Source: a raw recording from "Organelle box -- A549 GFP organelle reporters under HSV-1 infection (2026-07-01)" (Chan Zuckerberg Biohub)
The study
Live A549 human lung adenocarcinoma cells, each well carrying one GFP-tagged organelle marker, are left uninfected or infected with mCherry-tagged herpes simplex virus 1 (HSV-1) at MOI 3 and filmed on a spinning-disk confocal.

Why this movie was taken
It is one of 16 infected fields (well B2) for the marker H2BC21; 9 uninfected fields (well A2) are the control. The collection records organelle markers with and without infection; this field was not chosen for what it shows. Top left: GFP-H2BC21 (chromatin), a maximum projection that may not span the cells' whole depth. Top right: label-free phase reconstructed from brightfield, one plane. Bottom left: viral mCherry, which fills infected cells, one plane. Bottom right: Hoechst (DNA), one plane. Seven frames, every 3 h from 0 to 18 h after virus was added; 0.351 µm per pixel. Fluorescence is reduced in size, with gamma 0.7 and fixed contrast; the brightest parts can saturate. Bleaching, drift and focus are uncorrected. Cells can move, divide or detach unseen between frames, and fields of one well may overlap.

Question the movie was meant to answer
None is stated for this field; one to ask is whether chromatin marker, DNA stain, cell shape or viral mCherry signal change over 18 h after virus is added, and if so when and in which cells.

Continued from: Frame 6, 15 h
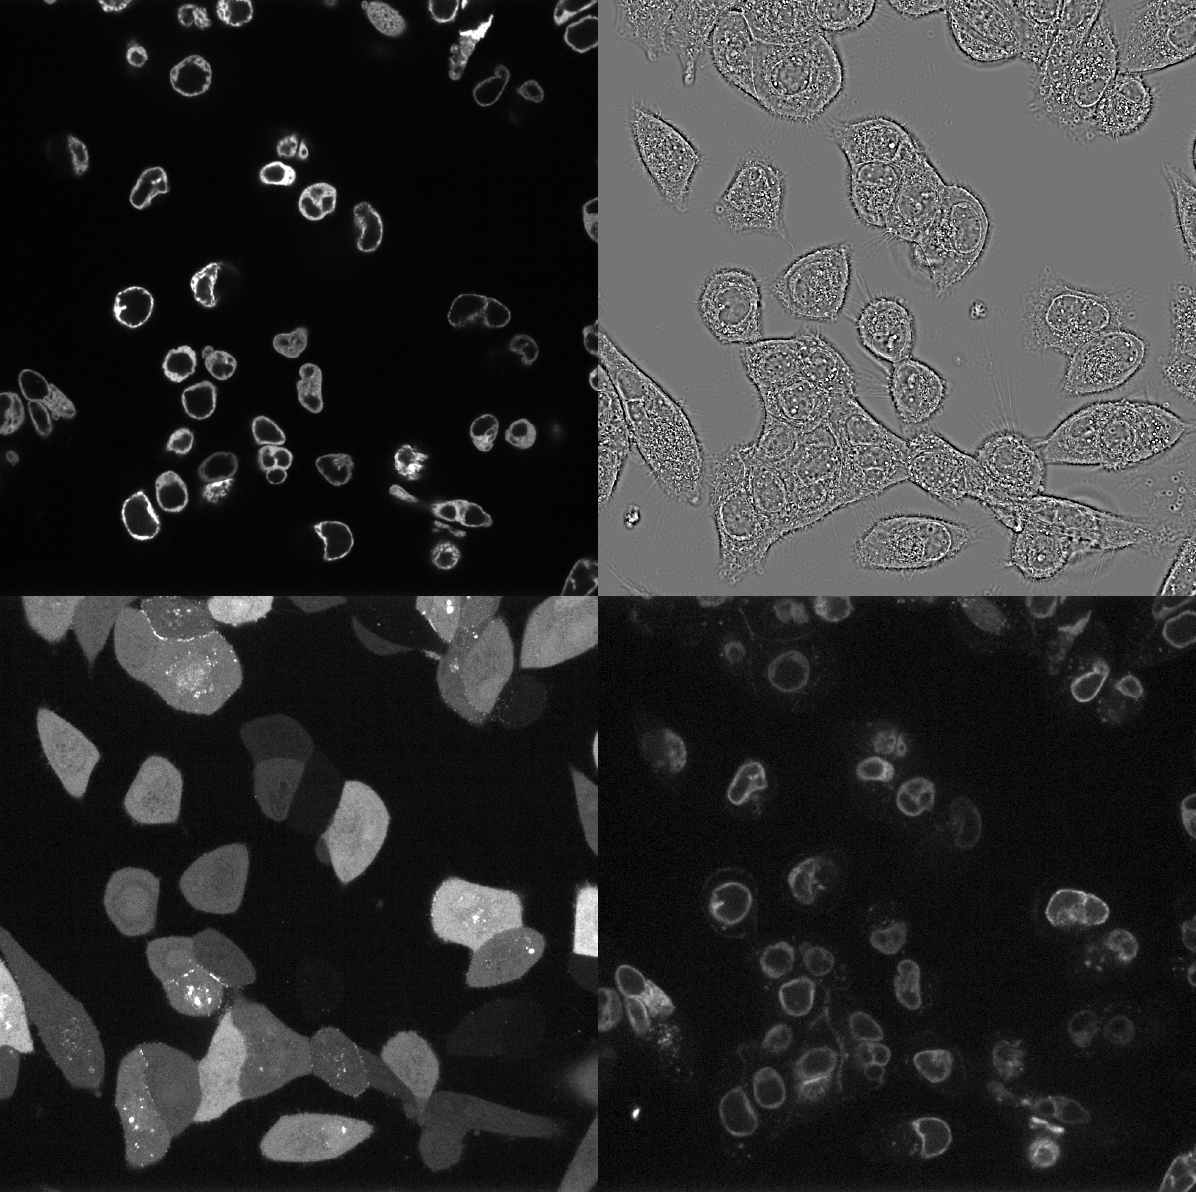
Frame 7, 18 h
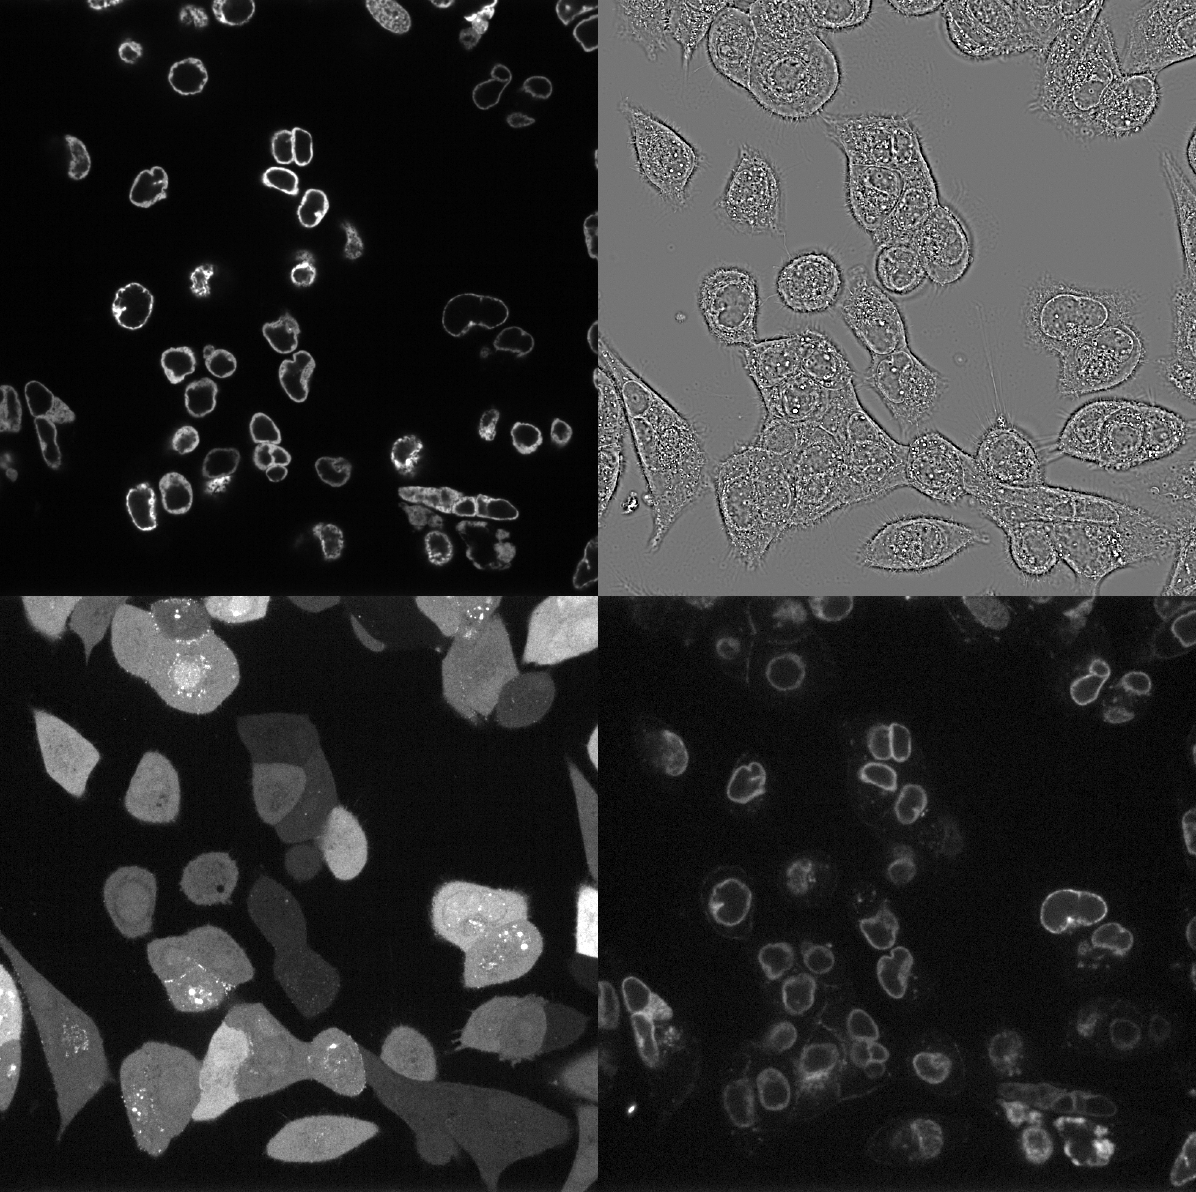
Infection is now catching up in the late cells, while more advanced ones collapse. The two late neighbours, near-negative at 15 h, have gained equal, moderate mCherry and the voids in their nuclei have enlarged into shells, yet both cells have spread out again. Their rounding at 15 h was therefore reversible, not a terminal viral effect. In the upper patch, the shell crossed by strands is now one histone-poor space with a small residual clump, and in a bright cell on the right the partition between two spaces has gone. Hoechst follows both shells, supporting coalescing replication compartments.

Two strongly positive cells have instead contracted by more than a third, one into a ball with an mCherry-free vacuole, and their chromatin shells have crumpled. This resembles the column-shaped cell's path and fits lost adhesion and nuclear tension, without proving that rounding is the cause. That cell still holds its mCherry, so it has probably not lysed.

One finely textured nucleus remains at the upper edge in a faintly positive cell. Almost all others look hollowed, partitioned or crumpled, but asynchronously. Uninfected fields support attributing this to HSV-1: over the same 18 h their mCherry stays at background, their chromatin keeps its texture, and their cells spread and keep dividing. In this field no clear mitotic figure has appeared since 6 h, consistent with the cell-cycle arrest reported for HSV-1 (PMC5676043).

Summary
HSV-1 uses the nucleus to transcribe and copy its genome. GFP-H2BC21 reports where host chromatin goes, and mCherry reports viral expression. At 0–3 h mCherry was undetectable, except faintly in one edge cell at 3 h, and most chromatin was finely textured. Some nuclei were already lobed or fragmented, and divisions continued until about 6 h, with no clear mitotic figure later. At 6 h about a quarter of nuclei lay in mCherry-positive cells, and in several chromatin withdrew around large gaps. By 9–12 h expression rose from about 60% to most cells, and multiple gaps gave way to single histone-poor spaces. By 15–18 h the late cells followed, leaving most nuclei as shells or crumpled remnants. Hoechst traced the same shells, so host DNA probably moved with its histones. In other work, expanding and merging viral replication compartments do this (PMC6832731); here they were inferred, not labelled. Patches contracted mainly by 6 h and later split. Some advanced cells rounded with crumpled chromatin, while others stayed spread or spread again, so shape followed no single course.

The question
Largely answered. All four readouts changed. mCherry rose broadly from 6 h (frames 6, 9, 15 and 18 h), unevenly, and was above background over every nucleus counted at 18 h. H2BC21 and Hoechst patterns reorganised from 6 h, first in a minority and in almost all nuclei by 18 h, sometimes before strong mCherry. One upper-edge nucleus was still textured at 18 h. Shape changed in a few cells from 3 h, mostly before visible mCherry, and was sometimes reversible, making it the least specific readout. Three uninfected fields showed no mCherry and no margination; their cell cover rose and nuclei increased from about 41 to 68, 24 to 44 and 30 to 52, while here they stayed near 43. A second infected field of the same well also hollowed. This supports an effect of infection, although each condition is one well. Hoechst dimmed in the controls too, so its fading is not a viral readout. Three-hour gaps make some cell identities uncertain, and single-plane Hoechst and mCherry are focus-sensitive.

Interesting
First, some nuclei hollow while mCherry is faint, notably in the column-shaped cell at 9 h, and the upper patch and the two late neighbours at 15 h. Reporter expression or maturation may lag replication. I am fairly confident of the order; imaging every 15 minutes with a live ICP8 marker and a viral polymerase inhibitor would test it.

Second, some neighbours with unequal mCherry at 15 h look nearly uniform at 18 h, in the left-central cluster, the lower-left pair and an upper-right pair, and the two late neighbours reach the same level together; other borders stay sharp. This could be cell fusion, which HSV-1 can cause, or the dimmer cells catching up. The brighter partner clearly loses no signal in the first two, which favours neither. Confidence is low; a membrane label, photobleaching of one partner, or glycoprotein B blockade would distinguish them.

Third, smooth chromatin shells crumple as some cells round or contract, as in the column-shaped cell at 15 h, but chromatin also collapsed in a lower-patch cell that only narrowed and in a spread cell near the upper edge. Lost tension or early death could explain it, and rounding is not required. The cause is insecure; lamin imaging, a death dye, and detaching uninfected cells would help.

